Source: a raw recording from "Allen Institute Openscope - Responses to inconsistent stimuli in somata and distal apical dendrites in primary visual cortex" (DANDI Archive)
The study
Mice on a running disc were habituated to visual stimuli with consistent features, then shown occasional inconsistent events during two-photon imaging of layer 2/3 or layer 5 pyramidal cell bodies or distal apical dendrites. The collection (50 sessions, 13 mice) was made to compare how these compartments respond and whether this changes with experience.

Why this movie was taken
One excerpt, not chosen for its content, from session 2 of 6 deposited for this animal. Awake head-fixed male mouse, 91 days old, Cux2-CreERT2;Camk2a-tTA;Ai93; primary visual cortex, 75 µm deep, targeting layer 2/3 distal apical dendrites (a few cell bodies may lie in the plane). GCaMP6f brightens when calcium rises. Left: fluorescence. Right: dF/F against each pixel's clip median, black 0% to white +101%, dim pixels damped; falls are not shown. Squares flow leftward throughout at 50 degrees/s; 25% reverse direction from 18.2 to 20.2 s. Running is low at first, mostly 0-9 cm/s, rises from about 24 s to 41 cm/s at 30-32 s, then falls; pupil 0.54-0.76 mm. 160 frames over 47.57 s, about 0.3 s each (9 raw frames averaged); 1.04 µm per pixel; motion-corrected, smoothed, no bleaching correction.

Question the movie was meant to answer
Does calcium signal change in any structures, where and when, and is any change related to the inconsistent flow or to running?

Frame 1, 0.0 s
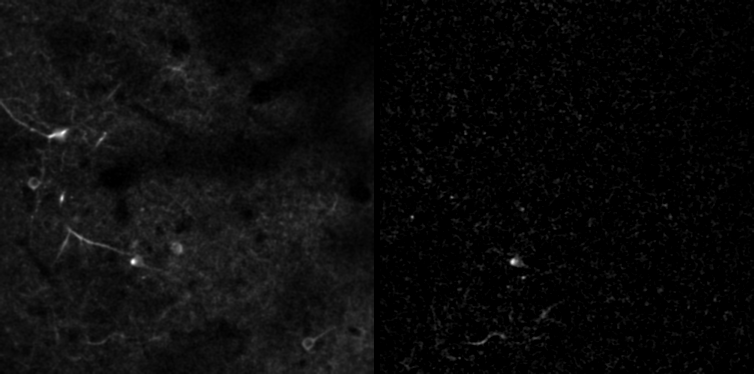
Layer 2/3 pyramidal neurons send apical dendrites up toward the cortical surface, where the tufts receive local input and long-range feedback. This plane cuts through those fine branches, which form the dim mesh, and also catches a few cell bodies. The ring-shaped ones have a dim centre because GCaMP6f is largely kept out of the nucleus. The dark bands and holes are probably blood vessels or their shadows. In such neurons, calcium enters through voltage-gated channels when somatic spikes travel back into the dendrites, and through NMDA receptors and channels during local dendritic spikes, so a bright branch need not mean the whole cell fired. The test is whether reversing a quarter of the squares, or later running, recruits these compartments.

For now the flow is consistent and running is low, and activity is sparse. One compact structure, a soma or thick dendrite at the end of a bright branched process, stands well above its clip median, while that process shows little elevation. A thin, winding dendrite-like segment and a fainter piece nearby are also raised; whether they belong to one cell is unclear. The bright cell with a long process shows no comparable rise, so its brightness probably reflects high indicator content or steadily raised calcium. A single frame cannot tell whether these signals are rising or decaying.

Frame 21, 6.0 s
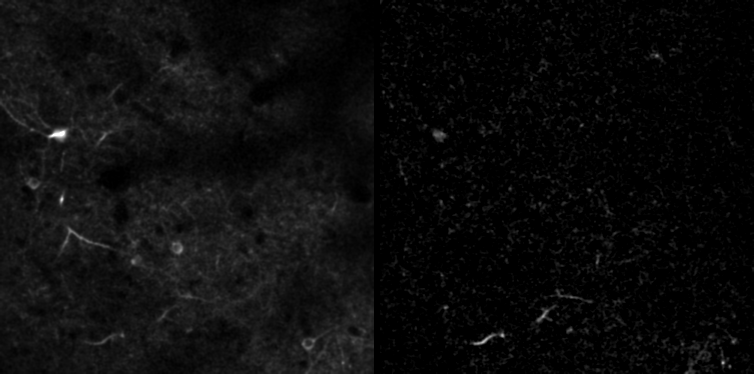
Individual dendritic trees fire and recover with no change in the visual flow and little running. At 1.2 s two arbors far apart loaded together: one around an oval, off-plane body near the bright cell, the other beside a ring-shaped soma that has a thin process of its own. Both were nearly clear by 1.8 s. At 3.9 s a third, thick-branched arbor lit up across many segments radiating from a common region, after a faint start at 3.6 s, and was almost quiet by 4.5 s. The arbor beside the ring-shaped soma then loaded again at 5.1-5.4 s. Such widespread, synchronous rises probably reflect back-propagating bursts or tuft-wide dendritic spikes, because a single synaptic input would more likely load one branch.

The compact structure active at the start fell back within about a second, so that signal was a decaying transient. The winding dendrite and its fainter neighbour went quiet, rose together at 5.1 s, had nearly faded by 5.7 s, and rose again at 6.0 s, when another nearby branch joined. Repeated co-activation suggests one cell or shared input. The bright cell's body is also elevated at 6.0 s, but fixed landmarks change with it, so a slight focus shift probably contributes.

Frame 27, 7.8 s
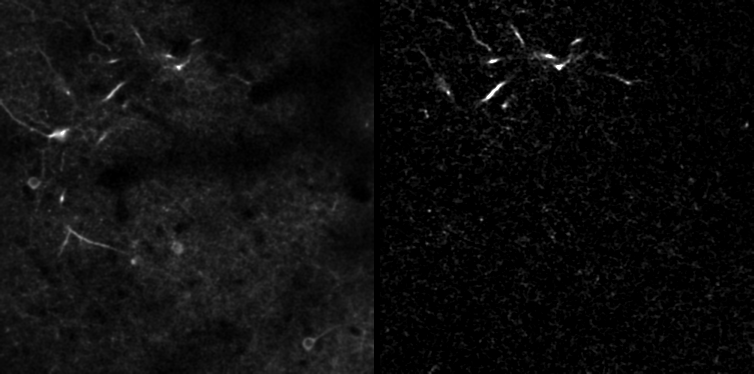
Two neighbouring arbors fired one after the other, while the flow stayed consistent and running low. The first, the oval-bodied arbor that also loaded at 1.2 s, began faintly at 6.9 s on both sides of its weakly raised body, probably a soma at or just off the plane. By 7.2 s calcium filled the thick processes and many fine branches together, held at 7.5 s, and by 7.8 s had left most of the branches while the body stayed raised. Involvement of a likely soma and branches in several directions favours somatic spikes invading the dendrites over a local branch event. Thin dendrites clear calcium faster because of their high surface-to-volume ratio.

As it faded, a second set of segments rose sharply nearby, after a faint precursor at 7.5 s. These are the same thick processes and forked dendrite that loaded at 3.9 s, so the thick-branched arbor, probably another cell's, has fired again after about 4 s.

The winding dendrite and its neighbours were quiet by 6.6 s, and the bright cell's modest rise also subsided. This spontaneous or ongoing-flow activity sets a high baseline for judging the reversal.

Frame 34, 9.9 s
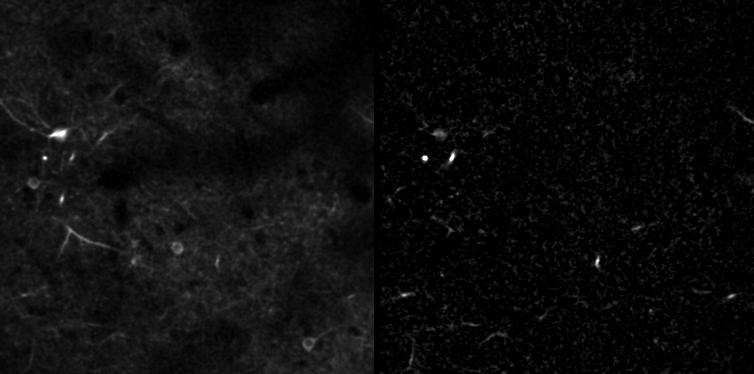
The second arbor's calcium cleared quickly: its thick branch and forked dendrite were far dimmer by 8.1 s and nearly at baseline by 8.4 s. This fading together fits a brief regenerative event followed by pumping and extrusion of calcium, limited partly by GCaMP6f's own decay. The same segments were faintly raised again at 9.0 s, possibly a weak second event, and quiet at 9.3 s.

The scattered rises at 9.9 s are probably not a network-wide event. Dendrites far apart and the bright cell's body rise together, but one soma now shows a clearer ring, a second process appears beside the bright cell's long process, and other branches disappear. This points to the brain moving axially, bringing different neurites into focus. One short segment rose earlier, at 9.6 s, when the plane looked unchanged, so it is a better candidate for real calcium entry. The bright cell's rise at 6.0 s now also looks more likely to be a focus effect.

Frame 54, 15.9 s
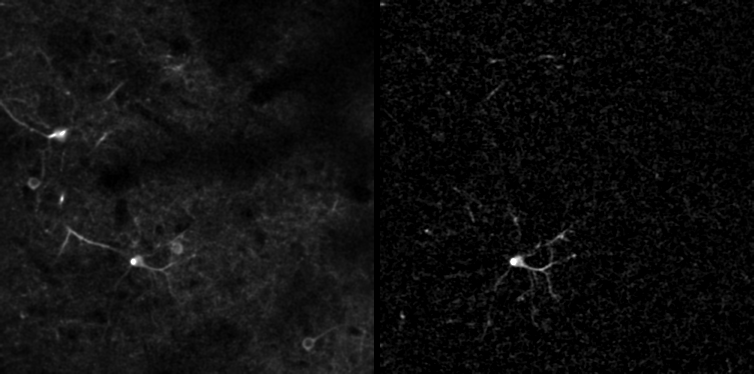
Individual neurons keep firing in turn, still before the reversal and with the mouse almost motionless. The oval-bodied arbor fired twice in quick succession, at 12.3 and 12.9 s, with thick proximal processes and fine branches rising together on opposite sides of its body. The thick-branched arbor loaded more weakly between, at 12.6 s. All were back near baseline by 13.8 s, when a few dendrite segments elsewhere rose and were gone by 14.4 s.

A tighter sequence follows. The arbor beside the ring-shaped soma with a process is loaded at 15.0-15.3 s, the thick-branched arbor at 15.6 s, and at 15.9 s the compact structure active at the start is strongly raised along with branches running out in several directions. It is probably a soma or a thick apical trunk at its branch point, and calcium filling so much of the tree favours back-propagating spikes or a tuft-wide spike. The bright forked process touching it again shows little rise, so it probably belongs to another neuron. Three trees firing within about a second at rest shows that such clustering needs neither reversal nor running.

Most scattered rises at 9.9 s had gone by 10.8 s, consistent with focus movement. A spot and short segment faded more slowly, so may reflect real calcium.

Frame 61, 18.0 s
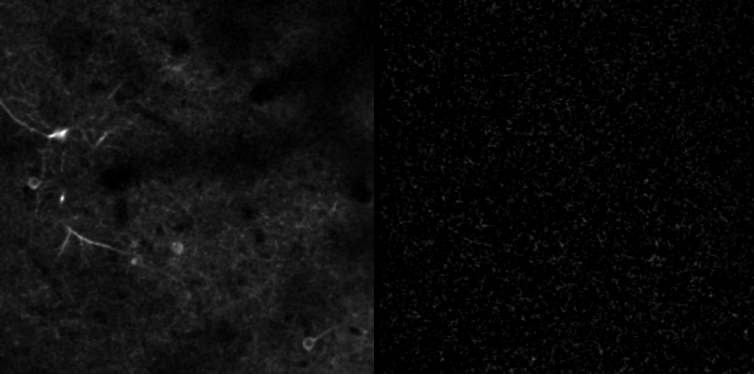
The neuron that fired at 15.9 s has cleared its calcium from the thin branches inward. By 16.2 s most fine dendrites were near baseline, while the compact body and a stump of its thickest process stayed strongly raised. The body then faded through 16.5 s and was barely raised at 16.8 s. This order fits one tree-wide entry of calcium followed by extrusion, which is fastest where membrane area is large relative to volume; somatic calcium signals also decay more slowly than dendritic ones in V1 layer 5 cells (PMC6974354). At 16.2 s, however, the bright cell brightened while the process beside it dimmed, as at 9.9 s. The plane therefore probably shifted, which may exaggerate the branches' abrupt loss and could also explain why the compact body then widens around a slightly dimmer patch.

At 17.7 s dendrite segments rose together, mostly in one region on the far side of the neighbouring ring-shaped soma, and were gone by 18.0 s. Fixed landmarks held, so a brief real calcium event is the better reading, although a small axial shift cannot be excluded.

Dendrites and somata are therefore quiet just before the reversal, giving a clean immediate baseline.

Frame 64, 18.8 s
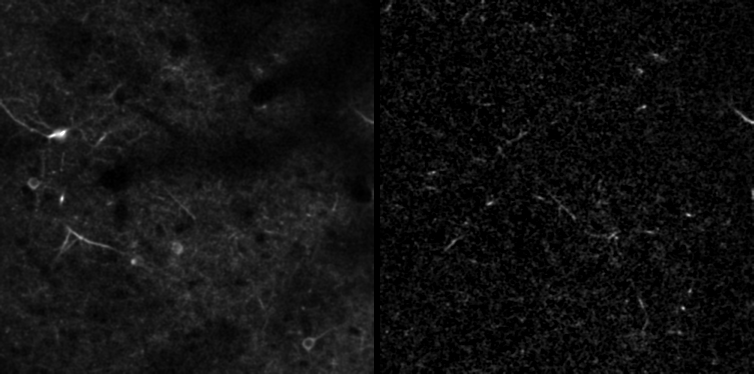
Fluorescence rises diffusely across the whole field soon after the reversal begins, together with scattered neurites. Little stands out at 18.3 s. By 18.5 s the background neuropil has brightened, and at 18.8 s it peaks about 11% above its median, the highest of the movie so far. It rises in every part of the field and even in the vessel shadows, so much of it probably comes from out-of-focus layer 1 processes, with stray light not excluded. At the same time short segments and spots appear far apart, including a straight dendrite in the middle of the field and a process at its edge.

Most somata and bright processes hold their shape, unlike at 9.9 s, apart from a second prong beside the forked dendrite. A large axial shift is therefore unlikely, though a small one could still bring thin neurites into view. No arbor fills around a soma as at 15.9 s.

The timing, within about half a second of the change, makes a weak, distributed response to the reversal possible, in many fine axons or dendrites rather than in whole neurons. The mouse is nearly still. But smaller diffuse rises also came during consistent flow, so one trial cannot separate a response from chance.

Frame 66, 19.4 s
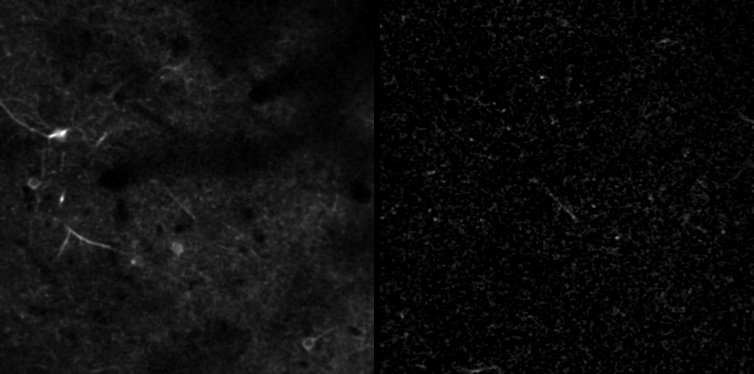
The diffuse rise that followed the reversal's onset is subsiding, and the field is returning to sparse, weak signals while a quarter of the squares still move backward. The background was still raised at 19.1 s and is close to its usual level by 19.4 s, so it lasted about a second. Most of the scattered segments raised at 18.8 s were gone by 19.1 s, and the forked dendrite had lost its extra prong. Somata and bright processes keep their shape throughout, so refocusing need not explain this fading.

A few neurites are the best candidates for real calcium. The straight dendrite stays raised in the same place from 18.8 s to now, falling only slightly, as a slow decay with a steady plane would. The process at the edge of the field stayed strongly raised at 19.1 s, then almost vanished by 19.4 s. Two compact spots far from both peaked at 19.1 s, one of them having flickered at 18.6 s, and a segment at another edge appears at 19.4 s. Such brief pieces could be local calcium entry in dendrites, boutons of active axons, or neurites crossing focus. No arbor has filled as at 15.9 s, so whole-neuron firing has not followed the reversal so far.

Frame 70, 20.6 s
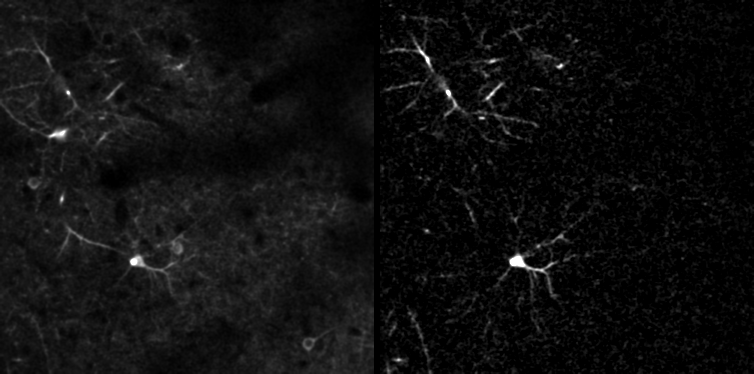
Three neurons' dendritic trees load with calcium within about a second, spanning the end of the reversal. The first, the thick-branched arbor of 3.9, 7.8 and 15.6 s, rose faintly at 19.7 s, peaked across many segments at 20.0 s and was fading by 20.3 s, so it began while a quarter of the squares still moved backward. The other two appear together at 20.6 s, after normal flow resumed. One fills thick processes on opposite sides of a weakly raised oval body, as at 7.2 and 12.9 s; the other is the compact cell of 15.9 s, whose body rose faintly at 20.3 s before its branches filled.

The neighbouring somata and forked dendrite look steady, so this is real calcium entry rather than refocusing. Tree-wide filling again favours back-propagating bursts or tuft-wide spikes.

The clustering could reflect a late response to the reversal or to its ending. However, all three cells also fired during consistent flow, and three arbors fired within about a second at 15.0-15.9 s with the mouse still. The mouse also makes a short run and its pupil widens at about this time, so arousal is a further candidate, and one trial cannot separate these from chance.

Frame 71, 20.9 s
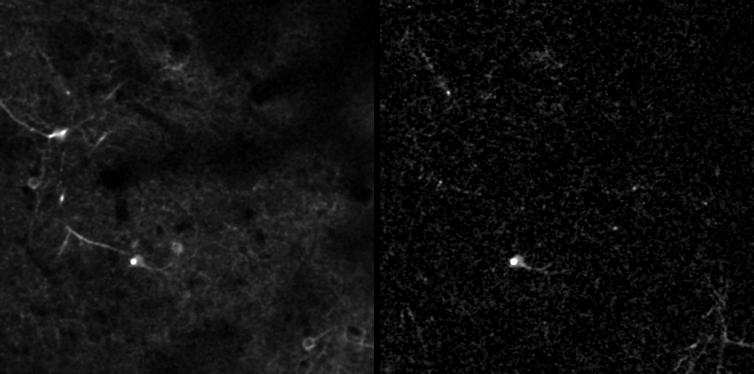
Calcium has drained from most branches of both neurons that fired at 20.6 s, while another arbor loads across the field, beside the ring-shaped soma that has a thin process. In the oval-bodied neuron, only the body, a spot on the adjoining thick process and faint traces remain raised. In the compact cell, one round part stays strongly raised beside a dimmer lobe and a stub of thick process. Faster clearance from thin dendrites explains this, and the major landmarks hold, so focus contributes little here.

The newly loaded arbor has branches rising together around a faint, dim-centred oval, probably a soma with an unlabelled nucleus. This layout favours back-propagating spikes, though a tuft-wide spike remains possible. It is the arbor that loaded at 1.2, 5.1-5.4 and 15.0-15.3 s.

Firing therefore continues in turn about 0.7 s after normal flow resumed. Four trees have now loaded within about a second, but each has also fired before the reversal, so the cluster still cannot establish a response to the reversal or its ending.

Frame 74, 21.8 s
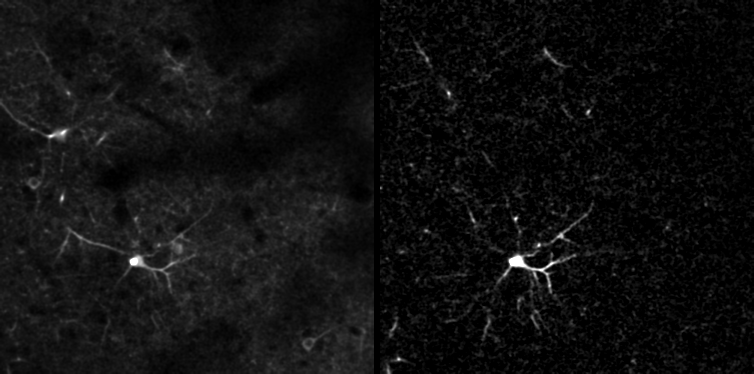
The compact neuron fires again, loading its whole visible tree with calcium about 1.6 s after normal flow resumed. Its body had faded from strongly raised at 20.9 s to weakly raised at 21.5 s, so this is a new entry, not a prolonged tail. By 21.8 s the body, a thick forking dendrite and finer branches in several directions are all raised. Filling within one frame interval favours a burst of somatic spikes invading the dendrites, but is too fast to show where it began. The forked process touching the body again shows no comparable rise, supporting its assignment to another neuron.

The arbor that loaded at 20.9 s had faded by 21.2 s. A separate dendrite near the edge of the field, one of the segments raised at 13.8 s, was raised at 21.2 and 21.5 s, then gone. At 21.8 s the oval-bodied neuron's body and thick process are weakly raised too, probably a second, smaller event. The bright cell and forked process look slightly different, so a small focus shift may add other faint segments.

Because the compact neuron also fired at 15.9 s, its repeated firing is not specific to the reversal.

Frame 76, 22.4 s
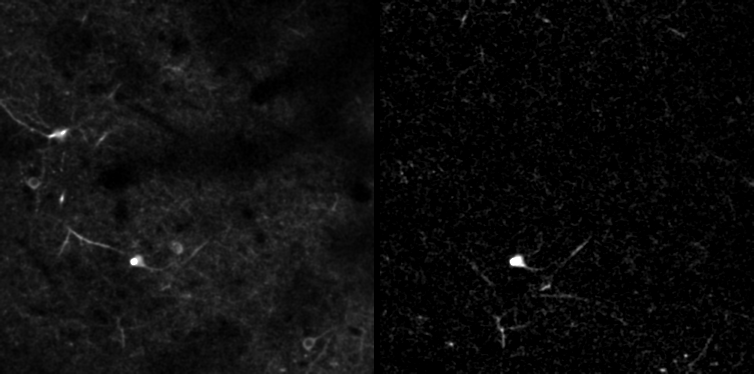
The compact neuron is clearing the calcium it took in at 21.8 s. At 22.1 s the same branches lie in the same layout but are dimmer, the finest most of all, while the body stays strongly raised. By 22.4 s the forking dendrite and most fine branches are nearly empty and the body is only beginning to fall, so decay continues from thin dendrites inward; the body's earlier decline could be hidden by the top of the dF/F scale.

At 22.4 s a branched segment and several straight neurites are raised in new places around the cell. The bright cell and forked process, which looked slightly different at 21.8-22.1 s, are back to their usual appearance, so the plane has probably settled by a small amount. The new pieces may be other cells' dendrites that have just taken in calcium, or parts of this still-loaded tree brought into view; one frame cannot tell which. A large shift is unlikely because the nearby somata hold their layout.

No new arbor clearly fills around a soma, about 2.2 s after normal flow resumed.

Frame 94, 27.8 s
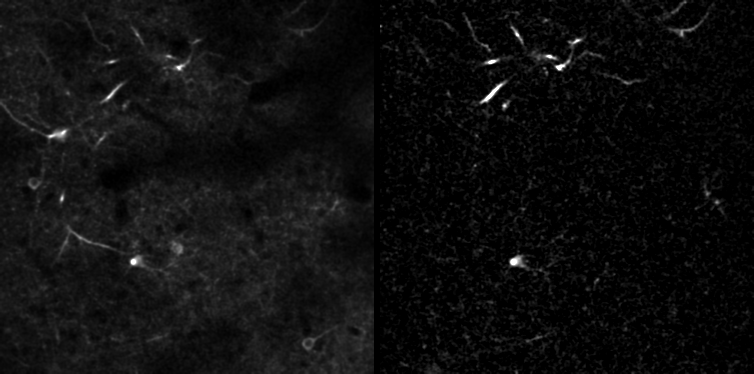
Individual neurons keep firing in turn as the mouse begins to run, with no field-wide loading of arbors. The compact neuron had nearly recovered by 23.9 s, then filled its body and branches again at 26.0 s. By 26.9 s its branches were mostly quiet, but the body stayed raised and rises again at 27.8 s, so it spiked repeatedly. Long dendrites near the edge of the field are raised from 25.4 to 26.9 s, probably another cell's tree.

Two short dendrite segments farther off were already raised at 25.1 s, while landmarks looked steady, which favours real calcium entry there. At 25.7-26.0 s, as running starts, the bright cell and other fixed structures change together more than at almost any other time. The plane therefore shifted, and some pieces visible then may owe more to focus.

The thick-branched arbor is weakly raised at 25.7 s and again from 27.2 s, and at 27.8 s loads strongly, its thick processes and thin branches radiating from a common region, as expected of a back-propagating burst or tuft-wide spike. It is the tree that fired at 20.0 s.

In other V1 work, running raises pyramidal visual responses, though disinhibition as the cause is disputed (PMC5030095). That could contribute here, but the same cells fired at rest.

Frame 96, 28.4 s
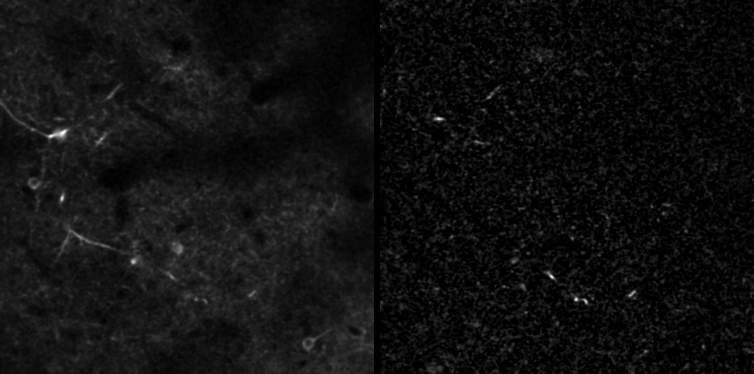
The thick-branched neuron that loaded at 27.8 s is clearing its calcium from the thin branches first, and no new arbor fires as running builds. By 28.1 s most fine dendrites were near baseline while the thick processes stayed raised in the same places; by 28.4 s only the thickest segment remains, faintly. This graded fading fits extrusion limited by membrane area relative to volume. A diffuse round patch at the arbor's centre is clearest at 28.1 s and lingers weakly, probably a soma just off the plane. That favours back-propagating spikes and makes this a different cell from the neighbouring oval-bodied one.

The compact neuron's body falls from strongly raised to near baseline over the same 0.6 s, ending its extended activity.

At 28.4 s, a few short segments appear beyond the compact neuron and one near the long-process cell. Nearby somata and the forked dendrite keep their layout, so local calcium entry is possible, but running-related axial movement could also bring these pieces into focus.

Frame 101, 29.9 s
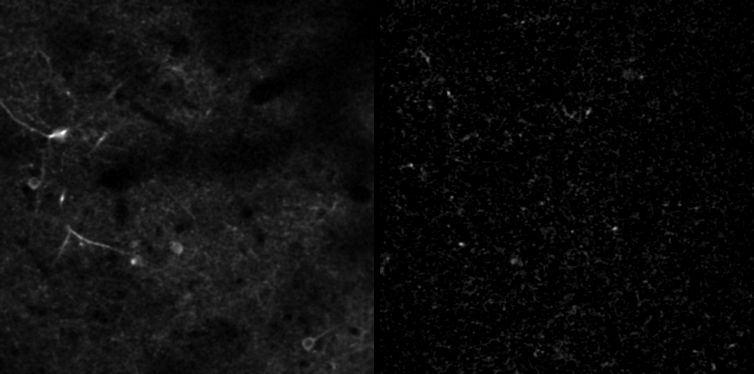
The compact neuron fires once more as running nears its peak, then clears its calcium within about a second. At 29.0 s its body and fine branches rise together. By 29.3 s the body is brighter still and one thick process remains filled while the thin branches fade, and by 29.9 s only a faint trace is left in the body. A soma's larger volume loads and clears more slowly, though extra spikes could also explain its later peak. The layout held throughout, so this is real decay after a brief burst.

Separately, several long dendrite segments near the edge of the field rose faintly at 28.7 s and strongly at 29.0 s, and most were fading by 29.3 s. Some belong to the dendrites raised at 25.4-26.9 s, so another cell's tree has probably loaded again. The short segments of 28.4 s had vanished by 28.7 s, so they remain equally uncertain.

The background neuropil also brightened across the field, peaking at 28.7 s about as high as at 18.8 s and settling by 29.3 s. Running-related input to layer 1 could cause this, but it also shows that such a rise does not need a flow reversal. A tiny spot beside the forked dendrite stays raised from 29.3 s, perhaps a spine or crossing neurite. No broad set of arbors has filled with faster running.

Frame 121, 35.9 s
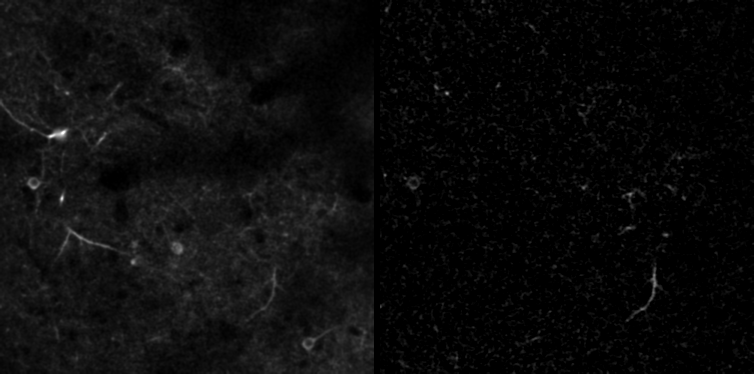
The compact neuron and several other cells load with calcium around peak running, and activity then passes on as running falls. The compact neuron fires at 30.5-30.8 s, fades by 31.4 s, and fires again at 31.7-32.0 s before nearly recovering at 32.9 s. Its filled branches differ between the two events, so a slight focus shift probably exposed other parts of its tree. At 32.0 s, long segments and a thick process near the field's edges are also raised. One segment persists in place at 32.9 s, favouring real calcium entry there.

At 32.3 s a second soma, touching the compact neuron and darker in its nucleus, brightens together with a thick process running from it, and fades to a trace at 32.6 s. This is direct evidence of a cell body and its dendrite loading together, as somatic firing would do.

A ring-shaped soma near the bright cell rises by about half in its cytoplasm at 34.4 s and more weakly at 35.9 s, without a visible dendrite, probably from spiking. At 35.0 s the thick-branched arbor loads again and is quiet by 35.9 s, when a long dendrite elsewhere is raised.

Activity is denser near peak running, mainly in the compact neuron and the edge dendrites, but one bout cannot show that running caused it.

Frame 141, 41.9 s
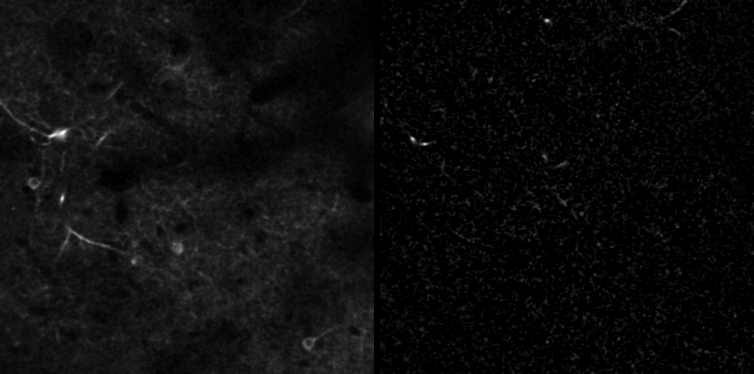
Activity passes among individual dendritic trees with the mouse back at rest. At 36.2 s the oval-bodied arbor loads, with a weak rise in the arbor beside the ring-shaped soma with a process. At 37.1 s the oval-bodied arbor loads again together with the compact neuron and the long dendrites near one edge, and a ring-shaped soma near the bright cell rises modestly. The compact neuron's body is still raised at 37.4 s and quiet by 37.7 s. This is weaker than its earlier events but shows three trees active at once without running.

The long dendrite raised at 35.9 s is near baseline by 36.8 s and raised again, more weakly, at 38.0 s with nearby pieces. The edge dendrites rise again at 38.9 and 41.0 s but not at 39.8 s. Recurrence in the same place suggests separate spike bursts or local dendritic spikes.

At 39.5-39.8 s several branches load together at another edge, as in a tuft whose soma lies out of view. A spot and a branch there are raised again at 41.6-41.9 s.

Beside the bright cell's long process, a short curved neurite is strongly raised at 41.9 s, while that cell's body is not. This could be local calcium entry, although a process also came into view there with the axial shift at 9.9 s.

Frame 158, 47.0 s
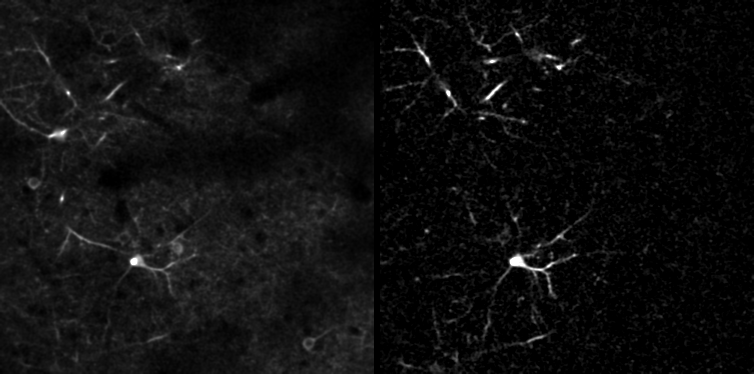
After a near-silent spell, three neurons' dendritic trees load with calcium within about a second, without any change in flow and with the mouse nearly at rest. The tuft at the field's edge brightens again at 42.8 s, a few short segments elsewhere at 43.7 s, and almost everything is quiet by 45.2 s.

At 46.1 s the thick-branched arbor fills strongly around a diffuse, weakly raised body; it is the tree that fired at 3.9, 20.0 and 27.8 s. It is nearly clear by 46.7 s, then rises again at 47.0 s in its thickest processes, so it has fired a second time. In the same frame the oval-bodied arbor near the bright cell loads, and the compact neuron fills its body and branches in many directions, favouring back-propagating bursts. The long dendrites near another edge and the soma touching the compact neuron rise weakly too. The forked process again shows little rise.

This cluster rivals that at 20.6 s, about 27 s after the reversal ended, and recruits the same cells. It weakens a reversal-specific reading of that earlier clustering and shows that fast running is unnecessary for such co-activity, though one trial excludes neither influence.

